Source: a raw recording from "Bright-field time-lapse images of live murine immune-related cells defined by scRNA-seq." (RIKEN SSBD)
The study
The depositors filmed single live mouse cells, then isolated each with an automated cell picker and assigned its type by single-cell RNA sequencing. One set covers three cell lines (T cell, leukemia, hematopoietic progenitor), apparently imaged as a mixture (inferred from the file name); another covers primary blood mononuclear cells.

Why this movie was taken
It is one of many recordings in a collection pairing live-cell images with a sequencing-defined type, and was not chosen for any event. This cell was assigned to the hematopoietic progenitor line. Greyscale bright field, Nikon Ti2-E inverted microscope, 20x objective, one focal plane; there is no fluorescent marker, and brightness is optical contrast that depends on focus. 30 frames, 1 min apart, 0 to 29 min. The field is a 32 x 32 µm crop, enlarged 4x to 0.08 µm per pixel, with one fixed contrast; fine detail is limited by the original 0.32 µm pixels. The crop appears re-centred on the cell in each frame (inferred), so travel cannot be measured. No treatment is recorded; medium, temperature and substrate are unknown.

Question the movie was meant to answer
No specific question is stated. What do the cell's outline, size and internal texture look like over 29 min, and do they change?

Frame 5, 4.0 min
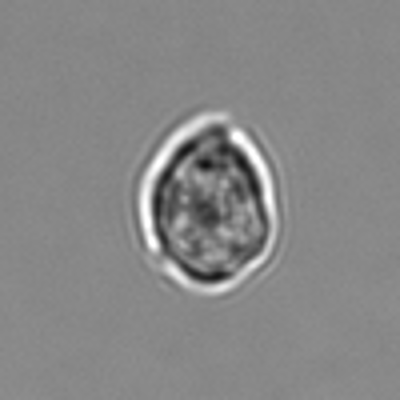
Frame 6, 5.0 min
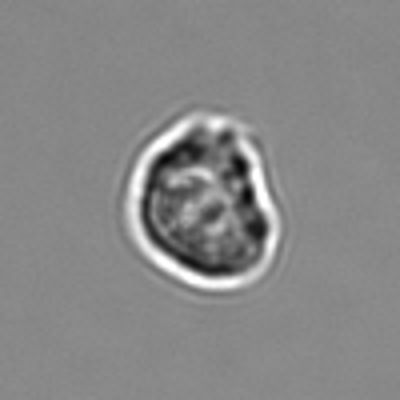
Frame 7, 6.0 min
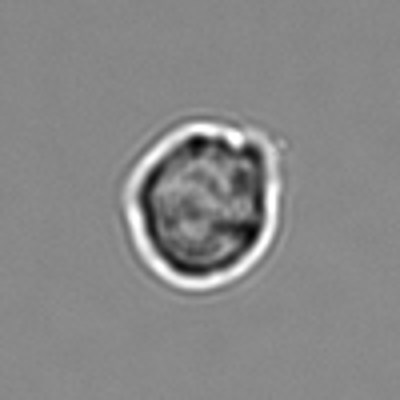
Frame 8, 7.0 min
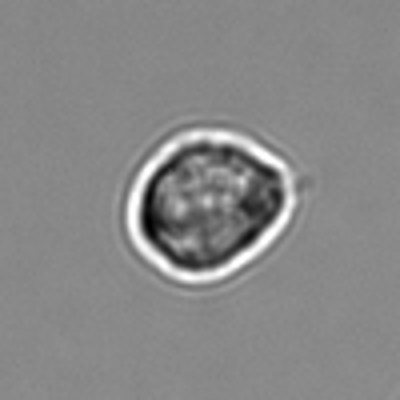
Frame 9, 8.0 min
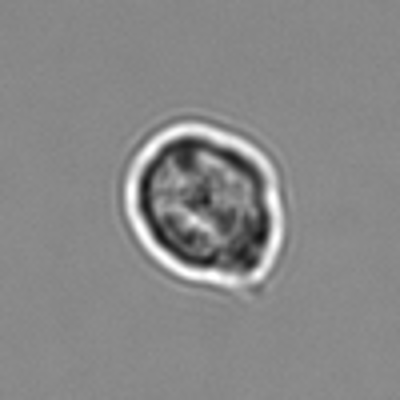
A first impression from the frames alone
The pole may circulate once around the cell in one direction over about 17 min instead of re-forming at random sites. Seen: if the most protruding end is followed frame by frame, it moves mostly in one rotational sense (clockwise as viewed). It is at the top at 4-5 min, top right at 6, right at 7, lower right at 8-9, bottom at 10, left at 12-13, left or lower left at 14-15, upper left at 16-17, top at 18-20 and upper right at 21 min. That is roughly one full turn, at about 20 degrees per min on average, with backward steps of about 30 degrees near 14 min and again at 22 min. The earlier notes treated these as separate poles plus a short turn at 6-8 min. Established: dissociated embryonic cells can show 'circus movements', in which a bleb travels around the perimeter, and some leukocyte-like cells turn with a chiral bias. Inference: three explanations fit: a travelling zone of cortical weakness or contraction, a cell with a stable rear crawling along a curved path, or slow rolling of the whole body. At 12, 13, 16 and 21 min the straight or hollow flank lies on the trailing side of the pole, which would suit contraction chasing it, although 5, 25 and 29 min do not fit. Pole choice is ambiguous at 9, 11, 13 and 17-18 min, where the cell has several corners or almost none.

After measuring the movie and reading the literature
Blood progenitor's tapered end drifts around the cell
In one of six filmed cells, a mouse blood progenitor's tapered end shifted smoothly about 214 degrees around its outline in 11 minutes and usually pointed away from where the cell moved next, but a full turn in a preferred direction is not shown.

First, what is not shown. A full turn in a preferred direction is not established in this cell or in any of the six recordings, and its mechanism cannot be tested at one frame per minute without a label.

The cell is a rounded progenitor about 13 µm across with one tapered end. From 10 to 21 min that end moves smoothly from the bottom, past the left and top, to the upper right: 214°, with 8 of 11 steps clockwise and none above 54°. Shuffled frames rarely give such a run (p = 0.0002), and 0 of 5 other recordings comes close (0 to 68°). The pole therefore remembers where it was a minute earlier.

The earlier part is soft. At 5 and 9 min the tallest corner lies elsewhere, and the clockwise story needs the second corner. The net at 4-21 min is 392°, but unbiased steps of the same sizes give at least one turn in some 17-min window 58% of the time, and over the movie 16 steps are clockwise and 13 anticlockwise.

What is the pole? A faint fixed background pattern registers in 29 of 29 frame pairs and lets the track be recovered. The pole points away from the next step in 24 of 29 steps (my count; mean cosine -0.46 against -0.16 by shuffling, p = 0.003). So in this cell it behaves mostly as a rear. That is clear in 1 of 6 movies, marginal in one and absent in four. From 5 to 13 min the track loops, which fits a trailing rear on a curved path. From 14 to 21 min the heading is steady while the pole sweeps 158°, which does not.

Evidence on body turning is divided. Of eight frame pairs with a strong interior match, four turn with the pole and four do not; across all steps the match is not significant once outline shape is removed, unless two poles are hand-picked. Re-centring of the crop cannot create rotation, but coarse time sampling could merge separate protrusions into one moving pole. Displacement jumps every fourth interval in this movie only; a stage or flow artefact could spoil headings, not pole angles. Two other progenitors move as if drifting.

The best reading, inferred, is a weakly polarised cell with a wandering rear. The nearest paper opened, PMC2808253, shows unstable uropods and frequent turning in T cells with disrupted microtubules; travelling curvature in non-adherent Dictyostelium (PMC3305346) is far faster and runs front to back. What remains new is one untreated example. The record reports nothing on it.

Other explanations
1. Chance plus choosing the nearest corner. FOR: all sign tests on unselected data are non-significant; two decisive early frames need the smaller peak. AGAINST: the 10-21 min continuity. As the account of 'one full turn in one direction' about 75%; it is compatible with the best explanation.
2. Travelling cortical weakness or contraction (circus movement), about 12%. FOR: pole sweep at steady heading, 14-21 min. AGAINST: backward steps; interior turns with the pole at 21-22 min in all three versions and at 10-11 min in two of three. The cortex was not imaged.
3. Whole-body rolling or spinning in drift, about 20%. FOR: the same interior matches; HPC 4_25 and 1_16 move almost straight (net 153 of 159 and 136 of 147 µm), as drift would. AGAINST: only 8 of 29 frame pairs show interior correspondence, and half of those disagree with the pole; weak, since texture changes with focus and out-of-plane rolling is not measured.
4. Instrument: displacement peaks every fourth interval (median 8.0 against 1.7-3.0 µm; p = 0.003-0.004 over periods 3-5, in 1 of 6 movies). Unexplained. Stage jumps would corrupt the headings, not the pole angles.
5. Separate protrusions at unrelated sites: open at 4-10 min, less likely at 10-21 min; 1-min sampling cannot exclude it.

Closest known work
Nearest opened: PMC2808253 (passages). T cells with disrupted microtubules lack a stable uropod, form small uropod-like protrusions that are transient and retract, and turn frequently. Same: unstable rear and turning in a leukocyte-lineage cell. Different: drug-treated T cells on ICAM-1; no circulation reported in the passages read.
PMC3305346 (opened in passages): regions of high curvature travel along the outline of Dictyostelium, also when non-adherent, at about 35 µm/min, absent in non-adherent myosin II nulls. Different: front to back along alternating sides, and much faster than here (about 20°/min on a 6.5 µm radius is about 2 µm/min; my arithmetic).
PMC5010735 (opened in passages): zebrafish progenitors alternate straight runs with blebbing tumbles that reorient them. Different: embryo, no circulating pole.
PMC9337749 (opened, searched words only): bleb review, nothing on circus movement found.
PMC3914813 (not opened, abstract opening): mentions protrusions travelling along the cell perimeter.
Circus movement itself is a recalled lead; searches found no open paper on it.
Left as new: only one description of a wandering tapered end in an untreated mouse progenitor-line cell.

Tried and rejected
Bright-ring segmentation failed in another movie and was replaced by an absolute-contrast mask. Pole by skewness: 18 clockwise, 11 anticlockwise, net 168°, sign-flip p = 0.63 overall and 0.098 for the best window; tallest point on that mask 17 and 12. Unfiltered background registration was ambiguous in frames without debris; high-pass filtering solved it. A check used a hand-set pole at 5 min (290°), so its alignment values (-0.55, -0.41) are replaced by those of a check. First interior test included outline shape and its median match (0.35) was near the null (0.30); the cleaner versions weakened the co-turning. The trailing-flank claim (12, 13, 16, 21 min) was not measured. A check was a script error.

